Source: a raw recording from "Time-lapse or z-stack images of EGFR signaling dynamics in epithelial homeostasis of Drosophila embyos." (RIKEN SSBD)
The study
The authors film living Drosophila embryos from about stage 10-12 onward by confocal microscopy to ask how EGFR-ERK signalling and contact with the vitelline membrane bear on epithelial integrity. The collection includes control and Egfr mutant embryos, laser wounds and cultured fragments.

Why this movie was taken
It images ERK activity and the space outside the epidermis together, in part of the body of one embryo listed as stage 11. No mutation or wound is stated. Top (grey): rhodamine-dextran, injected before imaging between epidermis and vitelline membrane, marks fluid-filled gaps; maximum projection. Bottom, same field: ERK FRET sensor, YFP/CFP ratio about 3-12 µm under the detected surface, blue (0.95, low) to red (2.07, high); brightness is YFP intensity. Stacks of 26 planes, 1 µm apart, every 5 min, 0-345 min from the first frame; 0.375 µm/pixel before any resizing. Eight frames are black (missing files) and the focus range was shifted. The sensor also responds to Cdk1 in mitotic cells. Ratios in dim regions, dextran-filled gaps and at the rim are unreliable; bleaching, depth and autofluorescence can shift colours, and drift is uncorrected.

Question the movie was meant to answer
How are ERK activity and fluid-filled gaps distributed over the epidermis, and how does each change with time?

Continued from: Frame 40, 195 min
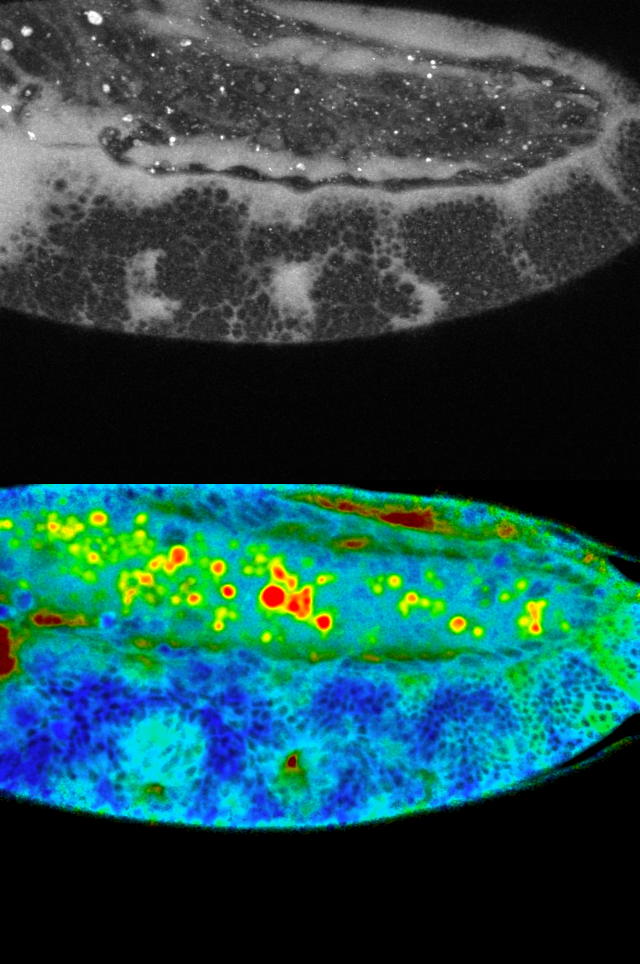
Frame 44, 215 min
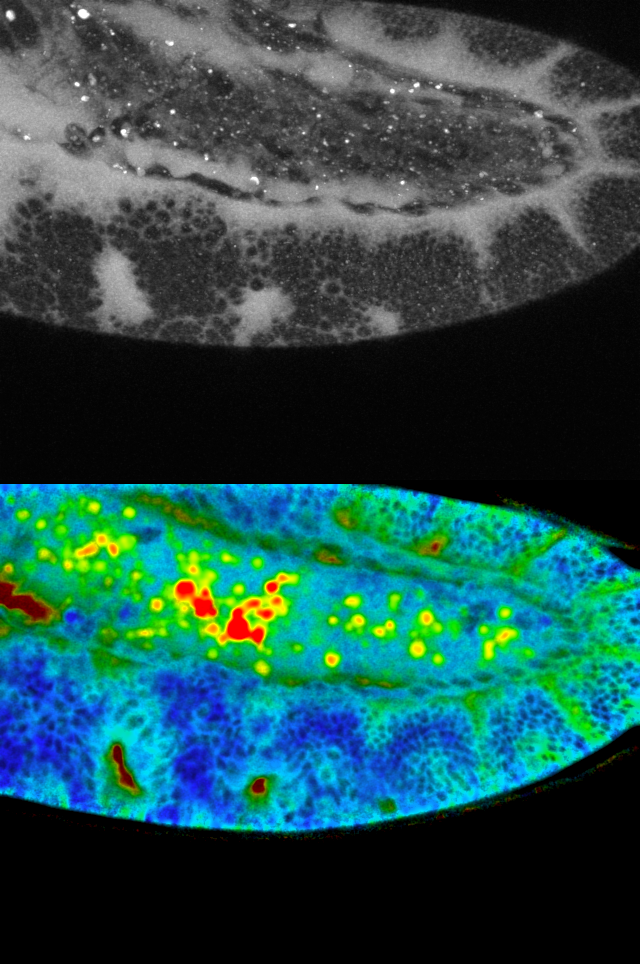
The farthest placode-like cluster now almost certainly invaginates, settling the doubt left at 195 min. Its two surface pools merge into one dextran-filled trough, while separate openings in the sensor image at 210 min join into a long dorsoventral slit by 215 min. The raised-ratio field narrows around the slit, as in the two earlier clusters, so all three probably sink in turn away from the tip, each after prolonged ERK activity. Sinking cells or falling ERK could narrow the field; the extreme ratio inside lies in fluid and is unreliable. The second pit widens again by 210 min and stays open.

Germ-band retraction now looks more likely than drift alone. Segments separated by deep notches fan around the tip and come into view on the far side of the depression, while the pits keep shifting away. Many tip cells stay in close contact despite moderately raised ratios, so contact does not require low ERK.

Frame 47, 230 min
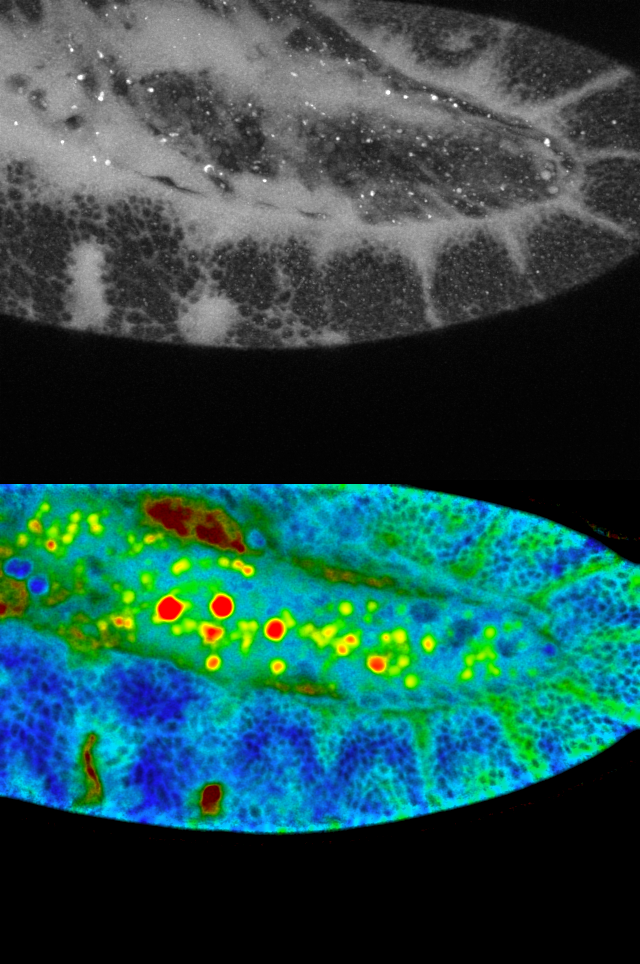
Germ-band retraction is now the best explanation for the moving segments. On the near limb, notches and pits move away from the tip, while a far-limb notch approaches it, a turning motion that uniform drift would not produce. The near-limb notches also lengthen toward the ventral side, dividing the epidermis into blocks whose interiors largely keep close membrane contact, at both low and moderately raised ERK ratios.

The tissue between the limbs is probably amnioserosa over yolk. Dextran spreads across it by 230 min, suggesting that it sinks as the germ band pulls. The extreme spots there gather into large spheres, more likely autofluorescent yolk or vesicles than ERK-active cells.

The tracheal placodes diverge: the farthest pit narrows while staying long, the second widens, and the first loses its last sensor-visible opening as its surface pool shrinks toward the margin, through closure or rotation out of view. Raised ERK remains mainly beside the farthest pit. Rounded cells dorsal to it become smaller or elongated by 230 min, perhaps finishing mitosis or being stretched.

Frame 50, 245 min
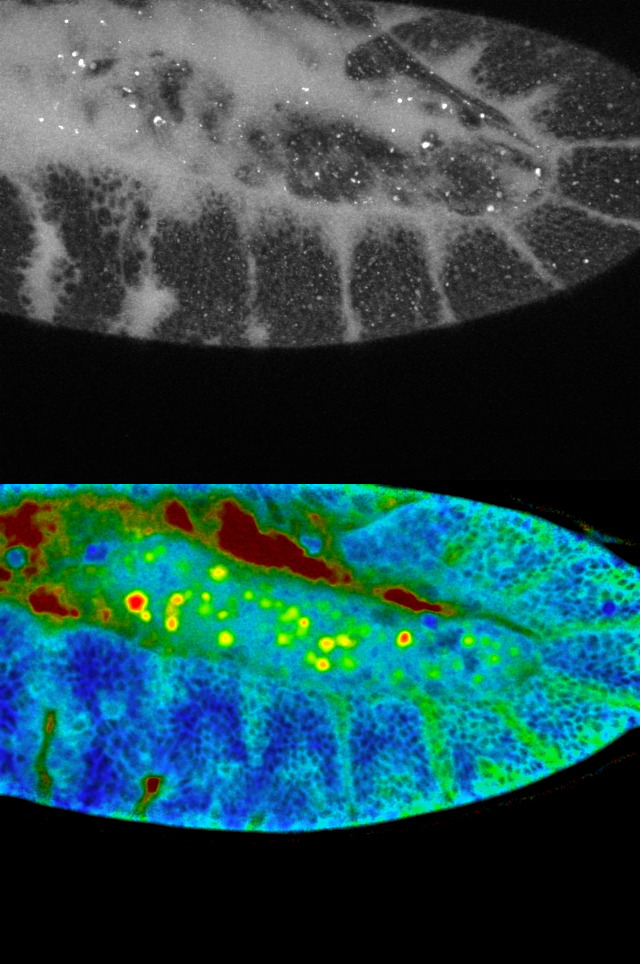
Germ-band retraction continues and now visibly shortens the segments. Near-limb grooves close to the tip move away from it faster than the farther pits do, so the intervals between the tracheal pits narrow, as expected if cells rearrange or change shape along the body axis. On the far limb, a blunt, smooth-edged block, perhaps the tail end, comes into clearer view beside a growing fluid gap that extends toward the tip.

The near-limb epidermis also regains membrane contact. Between the first two pits, dextran-outlined cells pack into a fine sheet by 240 min, and a narrow groove then links the first pit's pool to the dorsal notch by 245 min. That pool is still in view, so closure now seems likelier than rotation. Fluid thus becomes confined to segment borders, while rounded cells persist beside the second and farthest pits.

The farthest pit narrows as raised ERK beside it fades; the block interiors stay mostly low. The spheres over the yolk shrink or vanish within minutes, further favouring yolk or vesicles.

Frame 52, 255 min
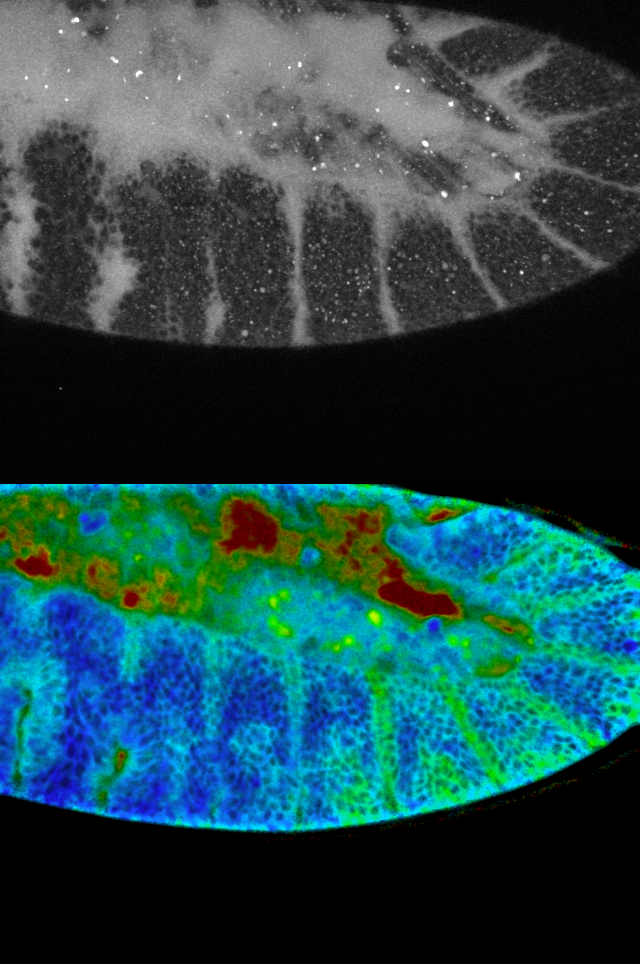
Germ-band retraction continues on both limbs. The blunt far-limb block moves steadily toward the tip and leaves fluid behind it, supporting its identity as the tail end and making the tip the posterior pole. On the near limb, the grooves keep moving away from the tip, fastest nearest to it, so most intervals narrow further. Meanwhile, the areas of close membrane contact extend dorsally into rounded lobes. Segments may be lengthening dorsoventrally as they shorten along the body axis, although pressing against more membrane would look similar.

The probable amnioserosa loses most of its remaining contact, mainly after 250 min: dextran covers its dark areas as the bright spheres dwindle, suggesting that tissue and yolk sink together.

Large rounded cells beside the second pit become fewer and smaller, consistent with mitotic exit and repacking. That pit and the farthest one narrow in the sensor image, while the first pit's pool lengthens into a groove. ERK stays mostly low in the block interiors, even as contact expands; raised ratios in the grooves may reflect fluid.

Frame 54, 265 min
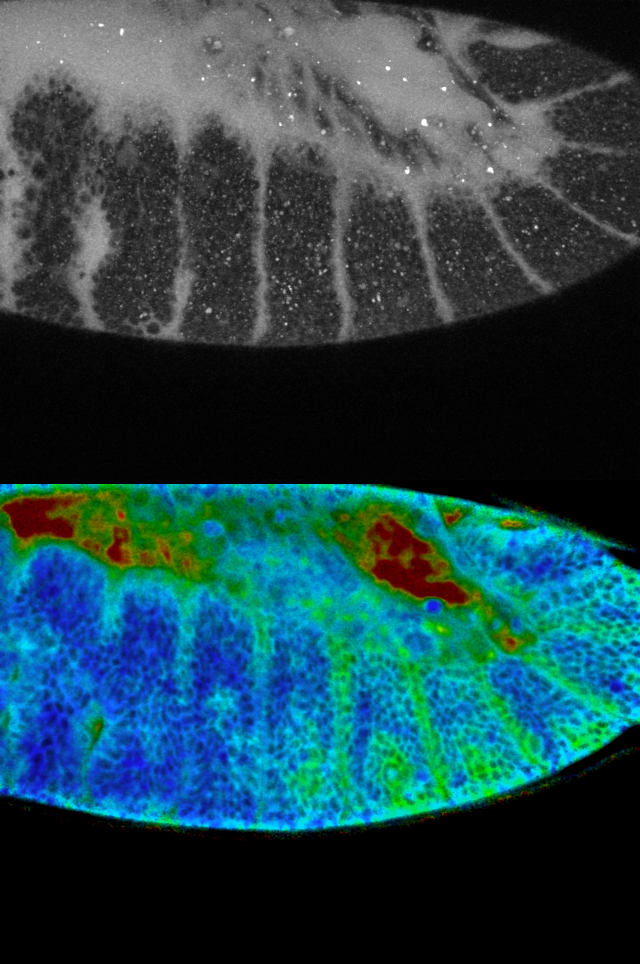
Germ-band retraction carries the near-limb segments farther from the posterior tip, with grooves nearest it still moving fastest and most intervals narrowing slightly. Their dorsal lobes also advance toward the amnioserosa. Dorsoventral lengthening could do this, but so could spreading contact or a shift of the whole epidermis, because the ventral margin is only the embryo's silhouette and not a tissue landmark.

The probable amnioserosa changes appearance: narrow, dextran-poor streaks appear across it by 260 min and become a fan of slanting ridges by 265 min, probably folds or stretched cells touching the membrane. The imaged range also moves toward the membrane around 260 min, so some ridges may have been present but unseen before. Sensor-visible tissue now separates two fluid- or yolk-rich areas.

The first pit's surface pool joins a continuous segmental groove by 260 min, as expected once an invaginated placode lies within a border. Beside its ventral end, a few rounded cells enlarge in dextran, perhaps entering mitosis.

ERK ratios become more distinctly raised in ventral patches of the posterior segments, where dextran remains scarce, while dorsal interiors stay low. Close contact thus still accommodates both states.

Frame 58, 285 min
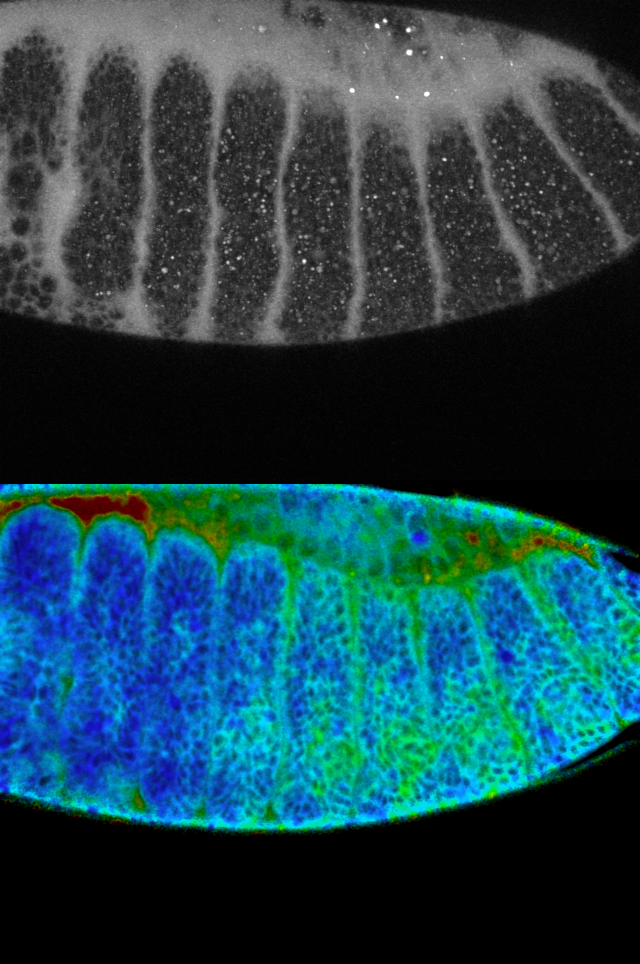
Germ-band retraction now carries the remaining far-limb segments around the posterior pole. The probable tail-end block reaches the tip by 275 min and is no longer distinguishable by 285 min, leaving segments almost side by side along one limb. Near-limb grooves still move fastest nearest the tip, and their intervals narrow by roughly a tenth. The dorsal lobes extend and gain smoother edges, by dorsoventral lengthening or by a dorsal shift of the whole epidermis, which these frames do not separate.

The second pit repeats the first one's course: its opening shrinks to a faint pore, and its surface pool joins a continuous groove by 285 min. Fluid is thus mostly sorted into segment borders. At the ventral margin of the segments farthest from the tip, however, rounded cells become larger and more numerous in dextran; their ratio stays mostly low, so mitosis remains unproven, and some may have come into view from the ventral side.

The ridges over the probable amnioserosa fade as it is compressed beside the advancing lobes.

Moderately raised ERK spans the ventral halves of several posterior segments, whose interiors still exclude dextran, so retraction has not disturbed this regional pattern.

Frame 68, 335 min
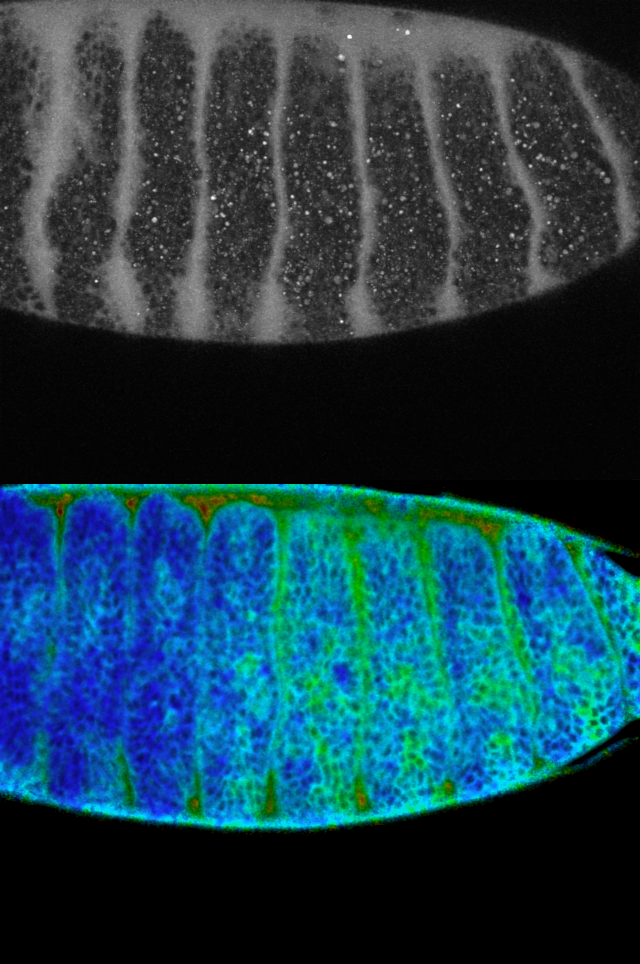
Germ-band retraction is probably nearly complete. The segmental grooves slow; those near the posterior tip turn more dorsoventral as their dorsal ends swing toward it. Intervals there widen slightly, so shortening along the body axis has stopped or partly reversed.

The epidermis now moves mainly dorsally. Cell texture across most of the posterior flank shifts by about 19 µm between 285 and 335 min, at nearly the same rate from dorsal to ventral levels. The dorsal lobes therefore advance, and the probable amnioserosa narrows to a thin strip, because the sheet moves as a whole, through embryo rolling or tissue translation, rather than because segments lengthen dorsoventrally.

Fluid pools widen at the ventral groove ends, first in farther segments and by 320-335 min nearer the tip, probably as ventral tissue comes into view; local furrowing could add. Rounded ventral cells give way to smaller profiles after about 310 min, which earlier mitosis or the same movement could explain.

Posterior interiors keep excluding bulk fluid. Their round dextran spots, perhaps endocytic vesicles or trapped droplets, persist without clear growth.

Raised ERK reaches farther dorsally in posterior segments, but the ratio barely changes when the same tissue is followed, so the pattern moves with the cells. Farther segments stay low, and close contact still accompanies both states.

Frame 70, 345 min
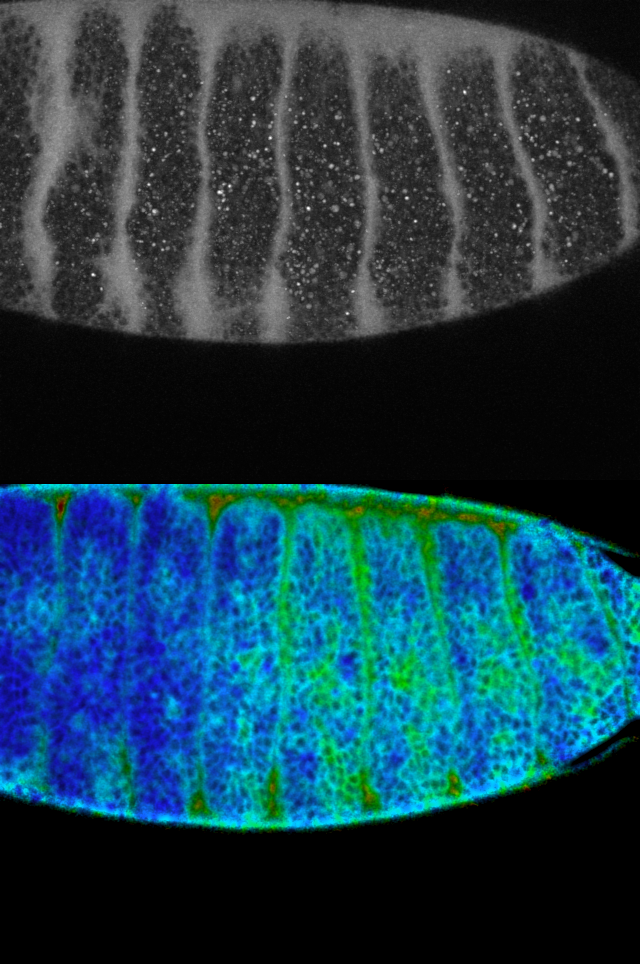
Germ-band retraction has all but stopped, leaving the posterior epidermis in a stable arrangement of segments. Over these 10 minutes the grooves creep only slightly toward the posterior tip and their spacing barely changes. The sheet still drifts about 3 µm dorsally as a unit, so embryo rolling or settling explains the remaining motion as well as active rearrangement does.

Fluid stays sorted into the grooves, their ventral pools and the strip beside the dorsal lobes. Segment interiors still exclude bulk fluid but keep their dextran spots, so most cells probably remain close to the membrane, while furrowing holds the borders away from it.

ERK remains patchily raised in the lateral and ventral parts of the posterior segments and mostly low in farther ones. One middle segment's dorsal lobe dims slightly, too little to mark a change in signalling.

Across the movie, gaps mainly followed cell rounding, invagination and furrowing. ERK rose before the placodes sank. In the late segments, interiors near the membrane carried both low and raised ERK, so contact did not predict regional signalling; the earlier dextran-poor band was too dependent on focus to test this. Association alone shows no cause.

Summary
The epidermis grows, divides and folds beneath a rigid vitelline membrane, so fluid fills spaces wherever cell apices withdraw. From 0 to about 85 min, waves of cells rounded up, probably in mitosis, and gaps outlined them; most then repacked.

Meanwhile, ERK activity was raised in compact, segmentally repeated clusters, probably tracheal placodes. It was raised one segment in from the posterior tip by 15 min and in the next cluster by 50 min; a third became distinct by about 85 min, though a raised patch overlapping mitoses lay there from the start. Dextran-filled pits followed in the same order, at about 80-105, 155-170 and 195-215 min, as the raised-ratio fields narrowed. ERK may have fallen, or active cells may have sunk out of the sampled depth.

From about 195 min, germ-band retraction became increasingly evident; far-limb segments rounded the posterior pole by 285 min. Thereafter the sheet mainly shifted dorsally as a unit, about 19 µm by 335 min, probably by rolling or translation. Fluid became sorted into segmental grooves, while ERK settled into a broad pattern: patchily raised posteriorly, mostly low farther away.

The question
The movie answers this partly. Gaps surround rounded cells (0 and 85 min), fill pits (170 min), then mark segmental grooves (245 and 345 min). The dextran-poor lateral band of 0-5 and 40-130 min appeared and vanished with the imaged depth, so it is not reliable evidence of membrane contact. ERK is low across most of the early lateral epidermis (0 min), high in placode-like clusters (85 min), reduced around pits (170 min), and regionally raised in posterior segments (345 min). From 285 to 335 min that pattern moved with the tissue rather than spreading through it.

The two are linked locally, since raised ERK precedes pits, but not generally: late segment interiors close to the membrane carry both low and raised ratios. A second embryo in the collection also shows raised ERK ovals bearing fluid-filled slits, but its late raised ERK lies in middle trunk segments with the posterior low, so the late pattern here may not be general. Causation remains unanswered in unperturbed embryos. Ratios inside fluid cannot be read, Cdk1 confuses mitotic regions, and changing focus and tissue movement limit comparisons over time.

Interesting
1. Two placode-like clusters kept raised ERK for roughly an hour or more before sinking, the first easing from a peak near 50 min before its pit opened. ERK is known to be phosphorylated in tracheal placodes before invagination, and mitosis can drive the sinking with EGFR signalling (PMC6707767), so ERK may prepare cells while another cue times it. I am moderately sure of the order, less of the delays, because mitoses mask the third onset. Film a tracheal marker, myosin and ERK in deeper stacks, and switch ERK off optogenetically before or during sinking.

2. Small ERK-raised groups lay ventral to the clusters: near the tip by 40-50 min, one from about 70-75 min that lasted over an hour, and others in neighbouring segments by 120 min. They could be chordotonal precursors, which use EGFR signalling to recruit neighbours (PMC6945037), or other local sites. The repetition is fairly convincing; their identity is a guess. Test with sensory-precursor and mitotic markers, and a *rhomboid* reporter.

3. Round dextran spots became larger and more frequent in segment interiors by about 285 min and then held steady to 345 min. They may be endocytic vesicles carrying fluid into cells, or trapped extracellular droplets. I am unsure. Image with membrane, Rab5 and Rab7 markers, and block dynamin with temperature-sensitive *shibire*.

